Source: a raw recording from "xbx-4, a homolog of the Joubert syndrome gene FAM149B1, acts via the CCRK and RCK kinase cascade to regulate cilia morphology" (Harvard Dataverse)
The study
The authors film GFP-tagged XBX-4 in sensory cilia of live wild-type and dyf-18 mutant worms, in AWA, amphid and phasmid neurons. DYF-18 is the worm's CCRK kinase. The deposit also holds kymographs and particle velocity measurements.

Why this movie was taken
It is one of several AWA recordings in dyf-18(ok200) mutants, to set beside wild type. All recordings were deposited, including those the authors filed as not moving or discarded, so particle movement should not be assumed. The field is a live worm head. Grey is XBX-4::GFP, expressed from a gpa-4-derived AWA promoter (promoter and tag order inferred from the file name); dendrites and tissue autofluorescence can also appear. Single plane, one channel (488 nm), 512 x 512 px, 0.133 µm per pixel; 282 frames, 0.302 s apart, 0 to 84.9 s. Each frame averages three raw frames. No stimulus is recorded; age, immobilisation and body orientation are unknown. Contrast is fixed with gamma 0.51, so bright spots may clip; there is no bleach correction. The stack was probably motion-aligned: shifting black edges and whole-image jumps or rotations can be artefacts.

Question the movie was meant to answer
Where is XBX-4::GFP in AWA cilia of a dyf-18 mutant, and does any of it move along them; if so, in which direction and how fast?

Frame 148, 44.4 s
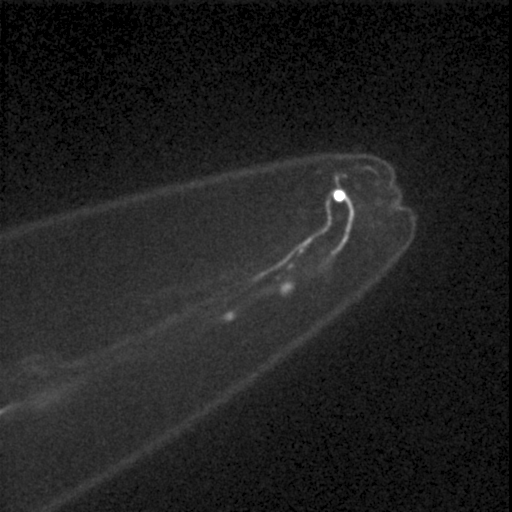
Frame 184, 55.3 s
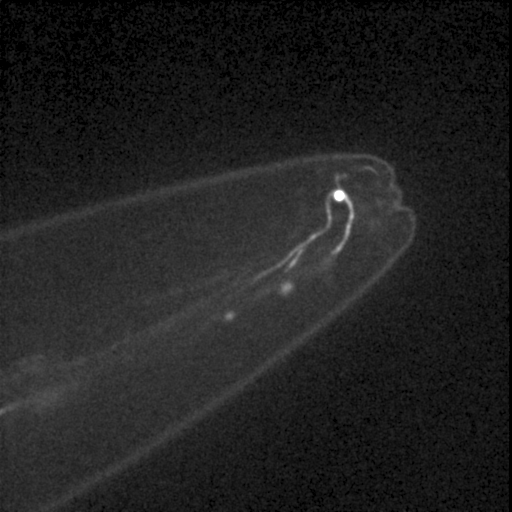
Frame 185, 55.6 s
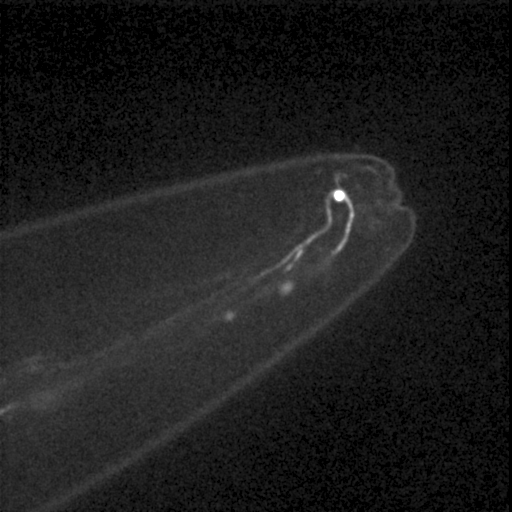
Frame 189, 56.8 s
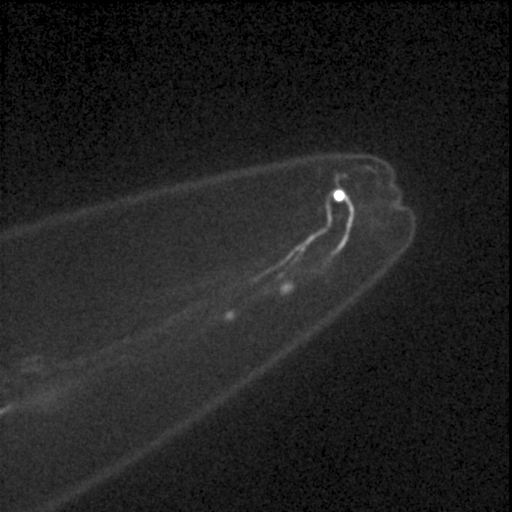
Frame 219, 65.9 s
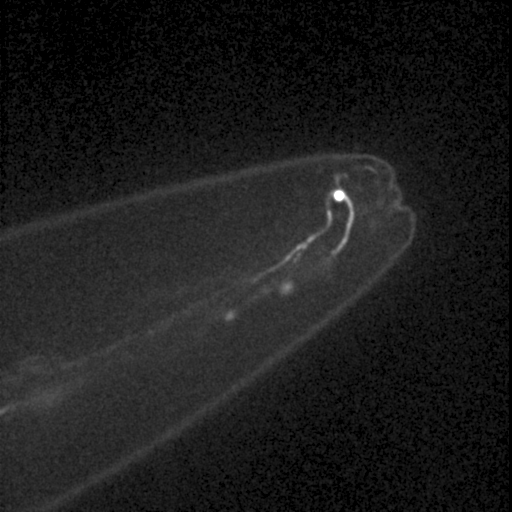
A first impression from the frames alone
Fast return runs end at a shared place short of the accumulation, and XBX-4 later leaves it outward. The frames show return runs fading or halting on this stretch at about 42, 52 and 58 s. The stretch then brightens at 58-60 s, and a cluster moves outward from about 60 s at about 0.8 µm/s. A second dwell lasts until about 69 s and ends in another outward cluster. Standing beads near the same place recur in other frames. By inference, returning XBX-4 may drop off dynein here and be reloaded onto outward trains, forming a recycling loop that skips the base. A local structural boundary, such as the end of a set of microtubules, could cause this.

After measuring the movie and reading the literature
Returning cilium cargo stops before a bright lump
In one mutant worm's smell-neuron cilium, three bright clumps of a tagged protein ran quickly back from the far end and none could be followed to a bright lump; two vanished about 4 micrometres short of it, and one of those was followed by a bright patch there and an outward-moving clump, but one such event does not show a recycling loop.

The tests that would prove recycling (photoactivation, motor co-imaging, a base marker, a wild-type comparison) were not possible here. Of those that could be run, several came out against a loop: only 1 of 3 strong return runs was followed by brightening and outward release, and two later brightenings had no return before them.

What is seen is still interesting. Three straight return runs come down the lower branch at 2.4-2.7 µm/s. None is detectable within 3 µm of the accumulation, although an artificial packet of the same or half the mass would have been found there in at least 97% of trials. Two runs hold roughly steady brightness from about 7.5 to 4.7 µm and then vanish at about 4-5 and 3-4 µm. The third ends at 7-8 µm, three frames before the movie stops.

When run B arrives, the stretch near 4 µm shows its largest step of the movie, and a cluster then leaves outward. A simple model of outward trains carried from upstream does not predict this (residual at the 99th percentile), but the same model shows nothing after run A and only weak excess at the later dwell and cluster. The rise also exceeds run B's own mass, so outward trains probably piled up there too. A partial hand-over in this single event is about an even bet.

The geography also matters. In the short process all detected traffic runs toward the accumulation at 0.6-0.7 µm/s; it leaves into the long process at a similar speed and accelerates beyond 8-9 µm. In movie 004, also dyf-18, trains enter a similar ball about 20 µm along and carry on. I infer that the accumulation is a mid-cilium bulge, not the base, so "skipping the base" is not what was observed.

No comparable strong return appears in 0 of 3 other dyf-18 movies on the traced paths, where strong injected packets were recovered. Wild type was not measured, so nothing here can be assigned to dyf-18. Frame averaging, gamma, clipping near the accumulation and drift would not create an ending at 4 µm, but make masses approximate.

The source paper was unreadable. The nearest paper opened, PMC5331336, already shows single dynein motors switching direction anywhere along worm cilia. What is left as new is bright XBX-4 packets vanishing mid-cilium: three runs, one animal, one clean hand-over.

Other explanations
1) Regular recycling loop at a fixed site. FOR: A and B end within about 1 µm of each other; B is followed by brightening and outward release. AGAINST: 1 of 3 runs, nothing after A, C ends at about 7 µm, and two similar brightenings occur without any return. Probability 0.12 as a regular loop; about 0.5 that signal from run B itself was partly handed to outward trains.
2) Fixed structural boundary. FOR: A and B end points; slightly longer persistence at 2.7-5 µm (4-frame autocorrelation 0.11-0.23 v about zero or negative beyond 7 µm). AGAINST: outward speed does not change there (it changes at 8-10 µm); C. Probability 0.2. Needs EM or a tubulin marker.
3) Outward trains alone, pausing by chance. FOR: the later dwell and cluster have outward tracks leading in. AGAINST: +6.4 residual at frames 192-201. Probability 0.2 for the 58 s event.
4) Focus or detection loss in a single plane. AGAINST: outward trains are sharp at 1.5-4 µm; injected packets are recovered. Probability 0.1.
5) Processing artefact. The 3-frame mean smears a 2.5 µm/s run by about 0.75 µm, equally along its path; gamma and 8-bit inversion make masses approximate; clipping is confined to about 1 µm of the accumulation; drift and duplicates excluded. None would create an ending at 4 µm. Probability under 0.05.
6) The accumulation is the base and the short process a dendrite. AGAINST: movie 004 and IFT-like trains in the short process; no base marker excludes it. Probability 0.12.

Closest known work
Nearest: PMC5331336 (passages opened). Single IFT-dynein motors in C. elegans chemosensory cilia pause and switch direction along the whole cilium (retrograde-to-anterograde 0.07/µm; 89% of switches are anterograde-to-retrograde), while dynein trains appear to turn only at base and tip. Same: reversal and loss away from the ends. Left as new: bright XBX-4 packets, not single motors, losing visible signal mid-cilium in dyf-18 AWA (3 runs, 1 animal).
PMC9454703 (review, passages opened): motors detach, diffuse and rejoin opposite trains (citing Zhang 2021); blocks in Chlamydomonas turn anterograde trains back; RCK knockouts accumulate IFT components; AWA microtubules more stable without DYF-18.
PMC9391949 (passages opened): dyf-18 AWA; AWA lacks clearly demarcated middle and distal segments; no transport in the passages read.
PMC13126320 (passages opened): xbx-4 behaviour.
PMC5451262 (abstract only): returning IFT-B partly reused at the base in Chlamydomonas.
PMC8500422 (abstract only): CCRK regulates retrograde trafficking in mammalian cells.

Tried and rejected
First kymograph path looped inside the saturated accumulation, inflating distances by about 1.5 µm; rebuilt. Threshold counts of returns did not separate from outward traffic in the crowded branch (5 v 5 at 13-17 µm) and are not used. Weaker candidate runs D-H had few frames on the line (2-5) and low z; candidate I had 7/8 frames but z mostly under 4, and is treated as suggestive only. My earlier view that the strong runs fade gradually at 4-9 µm was dropped: A and B are roughly flat from 7.5 to 4.7 µm. My earlier view that outward trains fully account for the later releases was softened: their residuals are positive though not significant. Wild-type kymographs not attempted. Searches found no direct match for mid-cilium reloading.

